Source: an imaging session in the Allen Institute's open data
# A motor cortex neuron that earned water with no sign of learning

For 27 minutes, one neuron in the motor cortex of a thirsty mouse controlled a water spout. The brighter the cell's calcium signal, the faster the spout approached. The mouse collected 101 rewards in 138 trials, which looks like competent use of a brain–computer interface.

The neuron's own record tells a different story. It had been more active in a short recording before the task, and it did not become more active with practice. Its bursts supplied only a fifth of the spout's travel. They clustered around licking, both just before the water and just after it, when firing could earn nothing. The cell behaved as a member of a circuit engaged by going for the spout, and it kept that role throughout. One thing did change as soon as the task started: two cells that had fired with it beforehand became much quieter.

## The circuit and the experiment

The cells lay 150 µm deep in primary motor cortex, in upper layer 2/3. This layer combines sensory input with signals from other motor areas and excites the deeper neurons that project to the brainstem and spinal cord. Tying reward to one of its cells poses a hard problem. The brain must discover which of its many activity patterns is being paid for, and then produce that pattern more often.

Mice can solve it in minutes. In a study of this kind of task (Daie and colleagues, 2026, bioRxiv preprint), the chosen cell, called the conditioned neuron, raised its response 2.2-fold within 40 trials while most neighbours changed little. Brief bursts moved the spout, mostly in the last second before reward.

Here, 22 hand-picked cells of unknown type were imaged 58 times a second in a five-month-old male mouse. Water restriction had begun five days earlier, so the animal was probably early in training. After 104 seconds of imaging with no task, the trials began. A sound opened each one, and the neuron had 10 seconds to bring the spout 7 mm forward. Arrival counted as a hit, and a lick then released water. There were 106 hits, five of them uncollected. The spout withdrew at least three seconds after each outcome, and after a hit the next trial waited for the neuron to be briefly quiet. From about trial 76, the same activity moved the spout 9% more slowly.

Response sizes below are changes in fluorescence as a percentage of a cell's baseline. A burst means a calcium transient exceeding 60%, which presumably reflects a volley of spikes. The microscope's tracker followed the brain's movements only once a second, so movement could itself change a cell's brightness. All measurements come from this one session.

## The spout mostly moved without bursts

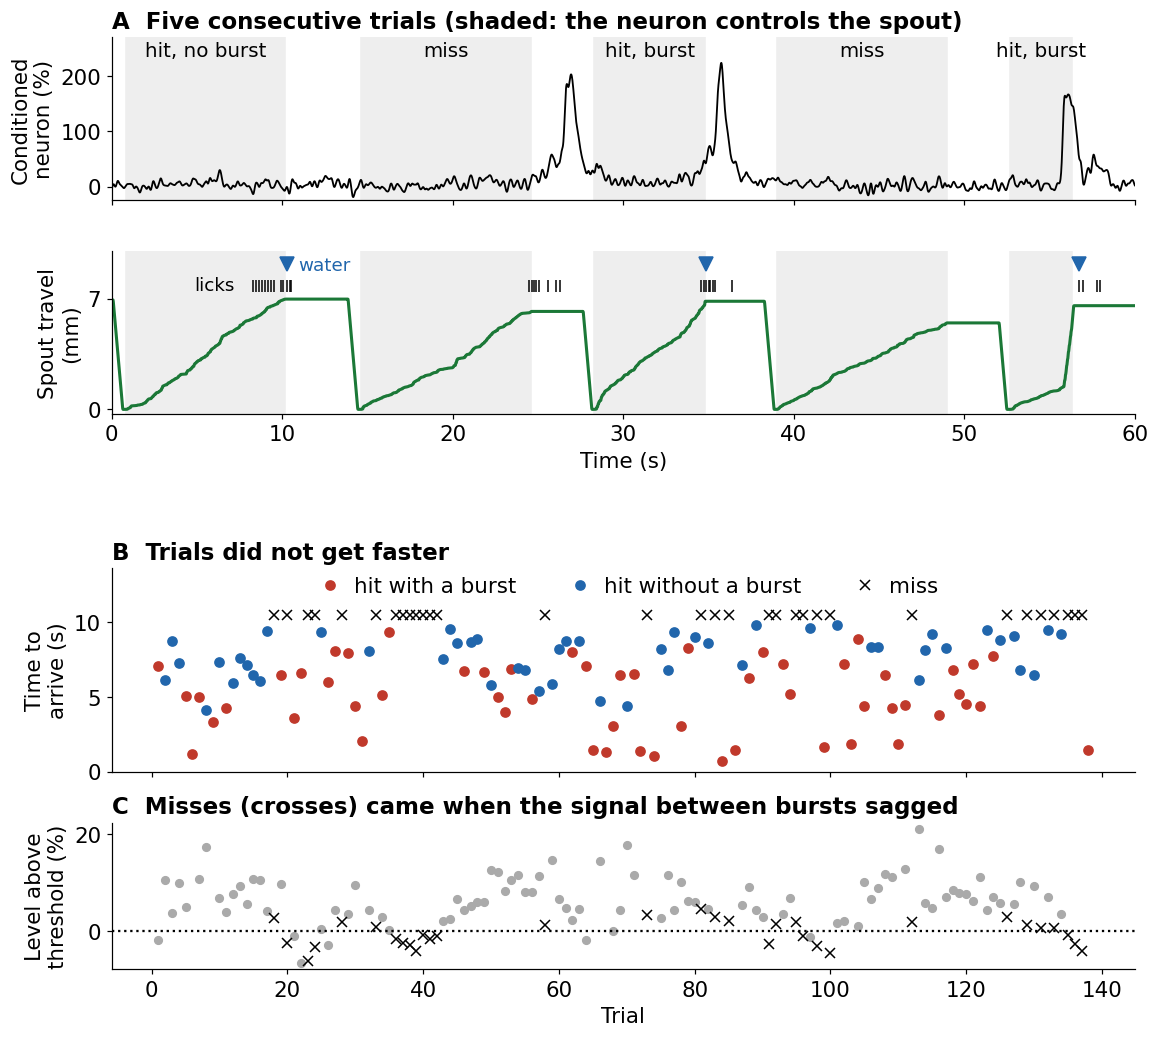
The conditioned neuron produced 113 bursts during the task, about four a minute. A typical one lasted 1.2 seconds and doubled the cell's brightness. Bursts were effective: they drove the spout at 4.2 mm per second, and hits containing one took a median of 5.0 seconds.

Between bursts, however, the spout crept forward at 0.77 mm per second, just enough to cover the distance in time (panel A). Bursts accounted for only 20% of all travel, or 17–26% with stricter and looser definitions. Fifty of the 106 hits contained no burst at all, and these took a median of 8.2 seconds.

The creep arose because the threshold for moving the spout sat at the cell's baseline brightness. Upward flickers of measurement noise advanced the spout, and downward flickers never pulled it back. In a replay with the rapid flicker smoothed away, hits fell from 106 to 77. The rest of the creep could include sparse spikes and light from surrounding axons and dendrites.

Success therefore depended on small, slow changes in the cell's level between bursts (panel C). Among trials without a burst, 31 of 39 succeeded when that level had been high over the preceding half minute, against 19 of 40 when it had been low. The two levels differed by only 4%. This wandering was weakly shared with the other cells (correlation 0.23). It could be a slow change in the neuron's firing, or a shift of the image by 1–2 µm, too small for the tracker to follow.

## The neuron showed no sign of learning

The three successive thirds of the session contained 33, 39 and 34 hits out of 46. The conditioned neuron's mean signal while it controlled the spout was 8%, 9% and 9% above baseline, with no trend across trials. Arrival times did not shorten (panel B). The neuron had a livelier spell around trials 56–75, with six bursts a minute. That spell faded at about the time the task became harder, and the last 20 trials held only two bursts a minute.

Nor did the neuron's timing win extra hits. Its trace, shifted to arbitrary times and replayed through the same rule, earned a median of 114 hits (95% range 105–120), no fewer than the real timing. Its activity from before the task would have succeeded in at least 95% of attempts. The cell spent 26% of that period in bursts, compared with 10% of the task, although the recording was short and the liveliest equal stretch of the task reached 24%.

A plausible explanation is that the circuit had little to gain. Waiting was usually rewarded, and a burst saved only about three seconds. Nearly half the hits followed no burst, which would weaken any teaching signal linking bursts to water. This is an interpretation: inexperience, modest thirst or a cell that is hard to recruit could also explain the result.

## The neuron was active on both sides of the water

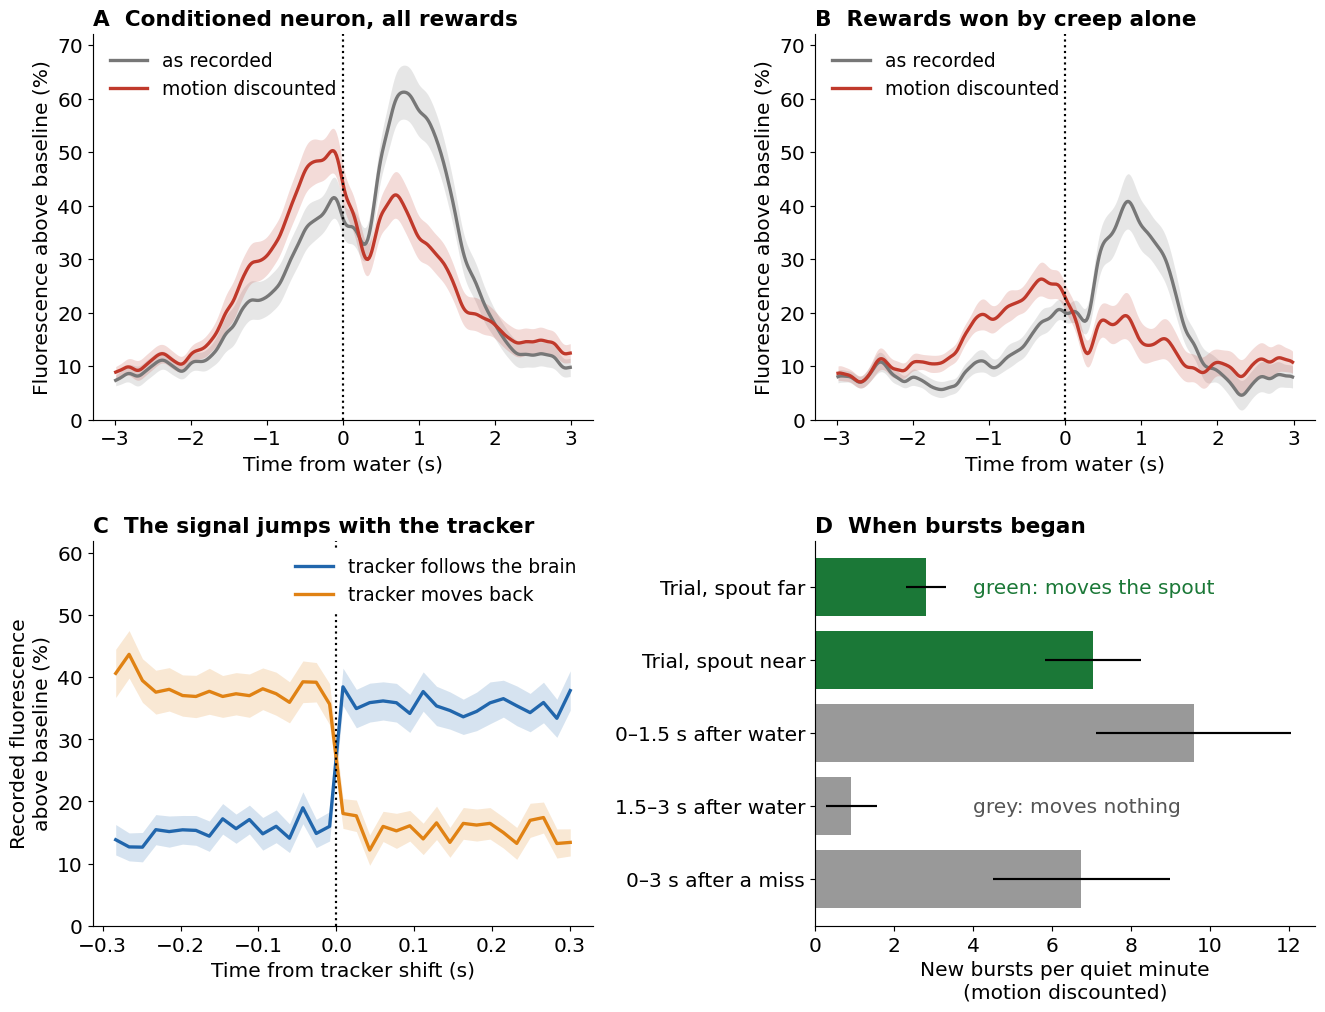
Around reward, the recorded signal had two peaks (panel A, grey). The first, averaging 41%, came just before the water. A rise there is guaranteed, since activity is what brings the spout in. The second reached 60%, at 0.8 seconds after the water.

That second peak owes much to motion. Licking moved the brain by about 6 µm, and the tracker followed late, so it was still displaced when the brain slid back. The conditioned neuron was the most sensitive of all the cells to this mismatch, changing by about 3% per micrometre. Its signal jumped by about 20 percentage points within one frame when the tracker shifted, and fell as abruptly when it returned (panel C). Motion thus dimmed the cell as licking began and brightened it afterwards.

With motion discounted, a rough estimate based on that sensitivity, the neuron reached about 50% just before the water and 40% after it. On trials in which the spout arrived by creep alone, the peak after water shrank from 42% to 19% (panel B). Some real bursts did follow the water. They began at about 10 per minute of quiet time in the next 1.5 seconds, against 4 per minute while the cell controlled the spout (panel D). Activity after water was present in the first ten rewards and was similar in the two halves of the session.

The useful bursts tended to come late. They began at 7 per minute once the spout had travelled 4 mm, against 2.8 per minute before that, although nearness and elapsed time are hard to separate. Overall, 77% of bursts began within a second of a lick, a window that covered 28% of the session. During trials, the burst usually came first.

The likely mechanism is input related to reaching for the spout and drinking from it. On that reading, influence ran in both directions. The creeping spout prompted the mouse to act, the action recruited the neuron, and the neuron finished the spout's journey. Part of the link to licking is automatic, however, because a burst brings the spout within reach of the tongue.

## Some neighbours peak as licking starts, others as it ends

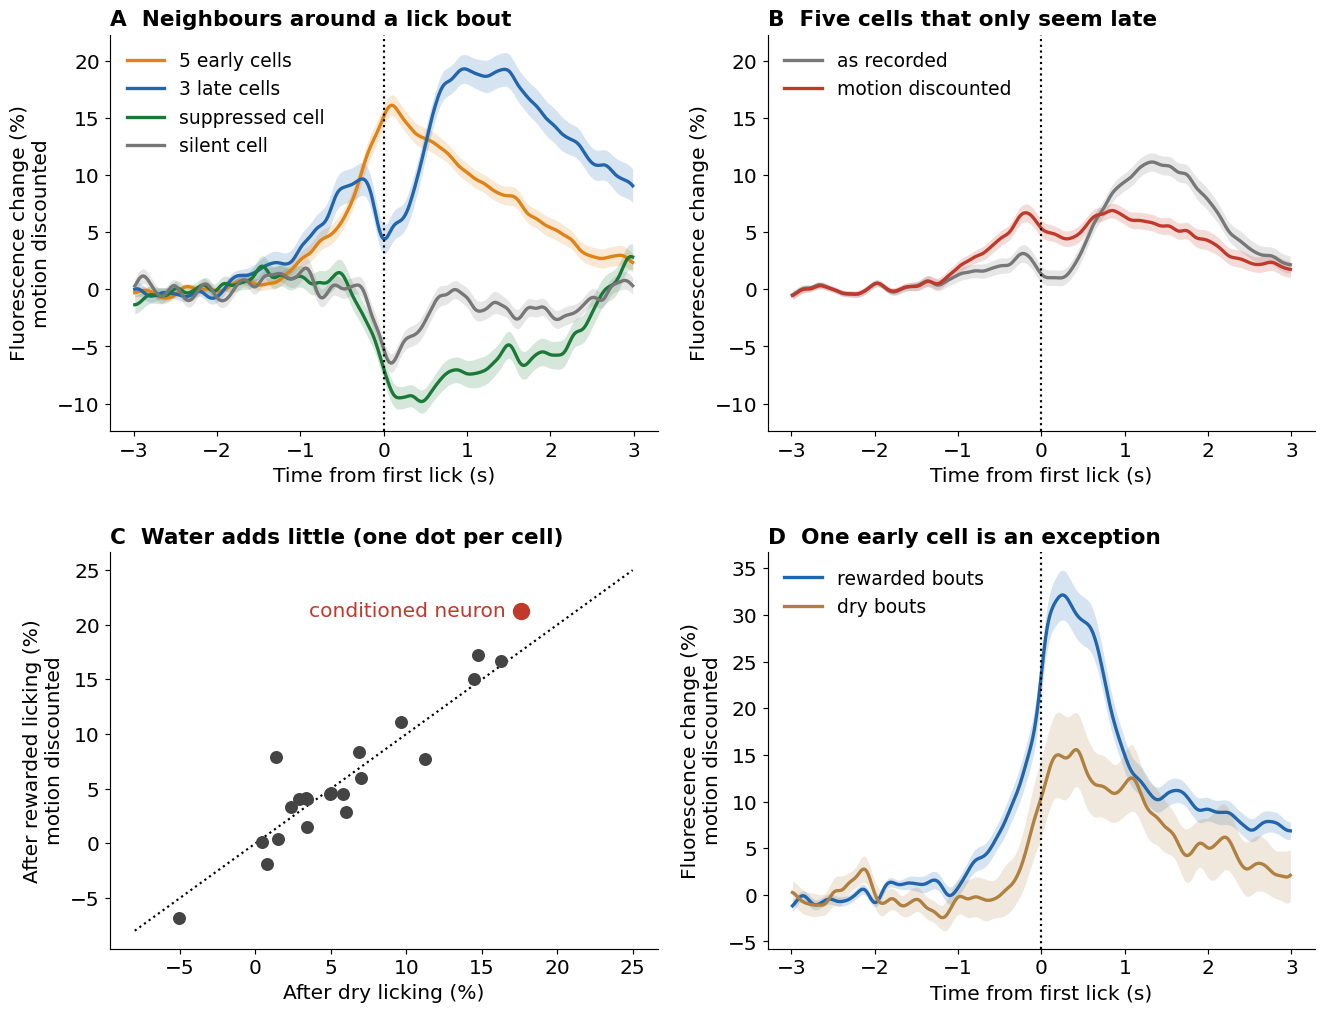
The tongue usually first touched the spout when it had travelled about 6.2 mm, and did so before arrival on 88 of the 106 hits. Bouts of licking lasted about 1.1 seconds. Across 129 well-separated bouts, 14 of the 22 cells brightened by more than 10%. In five of them, the late peak largely disappeared once motion was discounted (panel B).

Besides the conditioned neuron, eight cells kept a clear response (panel A). Five early cells were halfway to their peak 0.1–0.6 seconds before the first contact, and the strongest reached about 27%. Three late cells peaked at about 20%, 1.0–1.5 seconds after contact, around the end of the bout. They too had begun to rise before contact, so the two groups overlapped in time.

One silent cell, which showed no clear transients, gives a gauge of the remaining error. It dimmed by 10% at the first lick, and still by 6% with sideways motion discounted. The early cells brightened against this dimming, and the late cells stayed bright long after it, so motion is unlikely to have created either response. It probably exaggerates the delay between them.

The early cells probably receive signals related to starting the movement or sensing the approaching spout. They need not lead the movement, since licks that fell short of the spout went undetected. The late cells could reflect sensory feedback or an accompanying change of posture. Limb movements were not measured, so licking here stands for everything the mouse did at that moment.

## Water adds little to the activity that comes with licking

Sometimes the mouse licked and received nothing, for instance when the spout stalled just short. With motion discounted, the cells rose by an average of 6.1% in the second after 30 such dry bouts, and by 6.2% after 98 rewarded bouts. The same cells responded in nearly the same proportions (correlation 0.94, panel C). The conditioned neuron rose by 18% and 21%, with no reliable difference. In held-out stretches of the session, knowing when water arrived added essentially nothing to a prediction of the typical cell from licking and other trial events.

One early cell was more than twice as active at the start of rewarded bouts (panel D). It tends to fire with the conditioned neuron, whose activity helps decide which bouts are rewarded, so it may mark success rather than respond to water.

Two other cells brightened abruptly 0.4–0.5 seconds after the water, by 13% and 21%. But that was when licking usually stopped and the brain slid back, and the silent cell stepped up at the same moment. Only 6–7% remained with motion discounted, too little to establish a response to water. Motor cortex does carry reward responses that differ among cell types (Lee and colleagues, 2022, eLife). In this small sample, movement of the mouse and of its brain is enough to explain most of what looks like one.

## The conditioned neuron's partners quietened when the task began

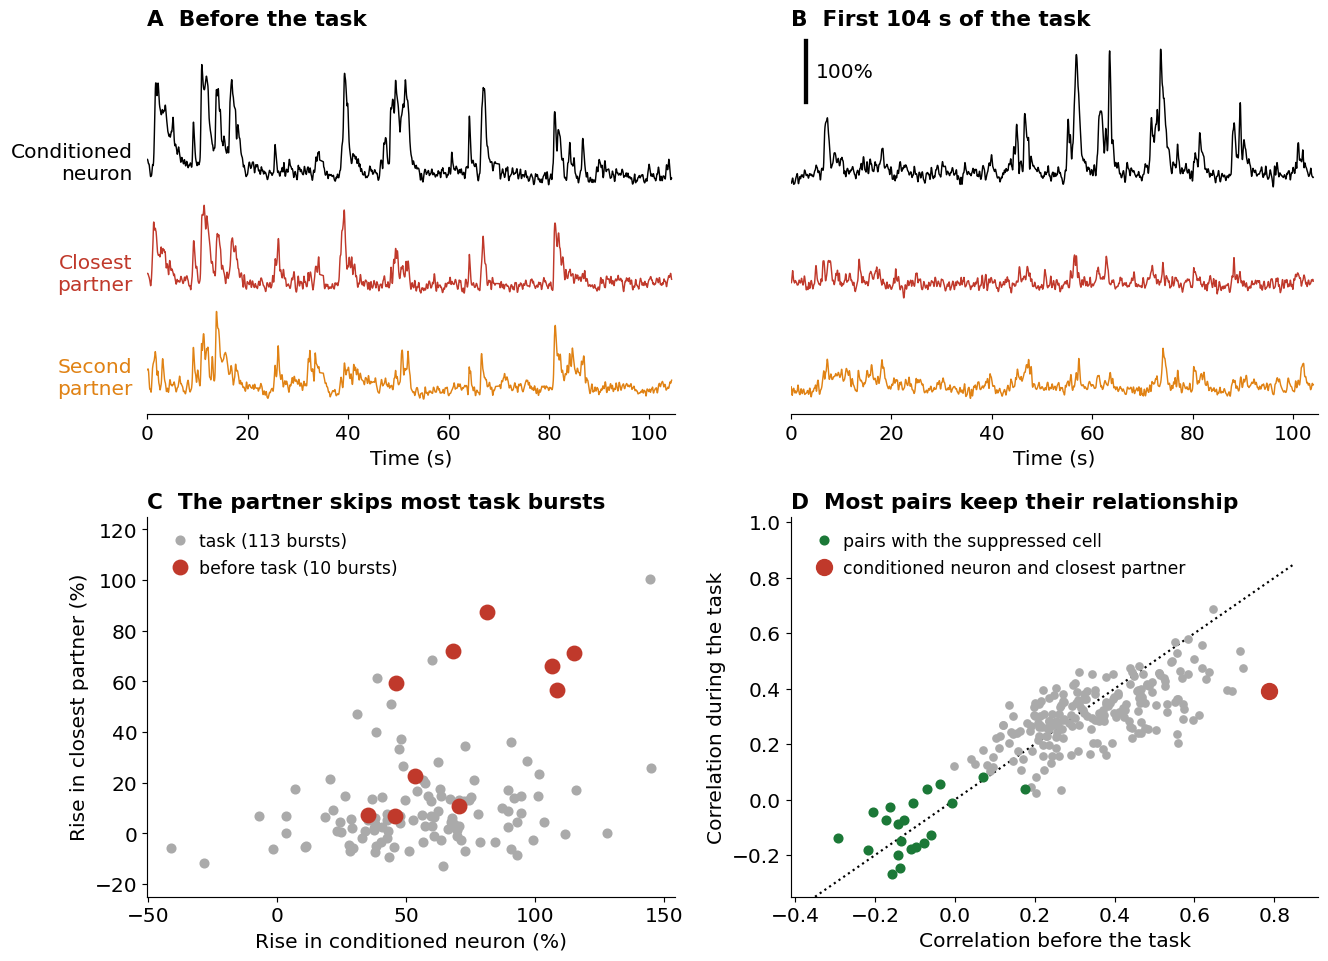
Before the task, the conditioned neuron fired as part of a trio (panel A). Its correlation with its closest partner, meaning the cell whose activity was most like its own, was 0.79. That was the highest of all 231 pairs. A second partner correlated with it at 0.60.

In the task, the conditioned neuron went on bursting, but mostly without them (panel B). Large transients in the two partners fell from six or seven a minute to fewer than one. The closest partner rose by an average of 46% during the ten bursts before the task, and by 9% during task bursts (panel C). The second partner's rise fell from 30% to 9%, although its correlation slipped only to 0.51. Correlation with the closest partner dropped to 0.39, and never exceeded 0.56 in any of 15 task stretches as long as the earlier recording.

Weaker bursts do not explain this, because the closest partner rose by only 11% during the stronger half of task bursts. Nor had it drifted out of view. Its baseline brightness was unchanged, and 19 minutes into the task it produced a transient larger than any seen beforehand. The cells also shared almost no frame-to-frame noise, which argues against one cell being measured twice. The link itself survived: 13 of that partner's 18 large task transients coincided with a burst in the conditioned neuron, where chance would give about three.

The change was present in the first minutes, so gradual learning is an unlikely cause. One guess is that at least two patterns of input can drive the conditioned neuron. One accompanies some spontaneous behaviour, rare during the task, and recruits the whole trio. The other accompanies licking and drives the partners only weakly: both were among the early cells, but rose by just 10–13%. Layer 2/3 motor cortex is known to change its coding with context, even for equivalent movements (Omlor and colleagues, 2019, Nature Communications). The evidence here rests on only ten spontaneous bursts, during which behaviour was unobserved, and choosing the partners from those same bursts will exaggerate the fall.

## The wider pattern was there before the task, including one contrary cell

Most other relationships survived (panel D). The average correlation between cells was 0.31 before the task and 0.28 during it. Pairs that were strongly coupled in one period tended to be so in the other, with a correlation of 0.82 across pairs, or 0.66 without the suppressed cell described below. After discounting what each pair shared with the other cells, which should remove much of the common background light, the agreement was still 0.54. The task seems to have drawn on existing wiring and shared inputs.

One cell ran against the rest. It was weakly anticorrelated with 19 of the other 21 cells before the task and with 17 during it. It dimmed by 11% as licking began, and recovered only about 1.4 seconds after the last lick. Sideways motion explained little of this, and the cell stayed dim after the silent cell had largely recovered. It may fire steadily during stillness and be inhibited during movement. Movement suppresses some neurons in deeper layers of motor cortex too (Schiemann and colleagues, 2015, Cell Reports), though a lingering change of focus cannot be excluded here.

## The start signal arrives but is not sustained

The start of a trial produced a small, fast brightening across the field, reliable in 12 of the 22 cells. The population rose by about 5%, peaked at 0.12 seconds and was back at baseline by 0.4 seconds. Five cells, including the conditioned neuron, rose by 6–8%, against 1.5% in the silent cell. The cause could be the sound, a startle, or the spout beginning to move. News of the trial thus reached this patch of cortex promptly, though some of the light may come from surrounding fibres, and it seldom set off a burst.

This response did not grow appreciably with practice, and the same cells tended to carry it in both halves of the session (correlation 0.74). Responses around licking were also stable. Each cell's time course matched between halves with a median correlation of 0.89, although only 0.43 for the part not shared with the rest of the field. The clearest change was in the strongest early cell, which fell from 34% to 21% while the image drifted about 11 µm.

Seven cells, including the silent one, never averaged more than about 8% above baseline around licking, too little to separate from motion and background light. Some of them produced occasional large transients, so they were alive and may serve actions that this task seldom called for.

## What the session suggests

From the first trials, the conditioned neuron had a place in the circuit: it was active as the mouse went for the spout, and sometimes just after it drank. About a hundred rewards left that place unchanged. The quietening of its partners shows that the cell could be driven without its usual companions, so its bursts were not tied to a single ensemble. My guess is that what was missing was a reason to drive it earlier. If so, raising the threshold above the noise, so that only bursts move the spout, should shift activity from the time of licking towards the start of the trial.

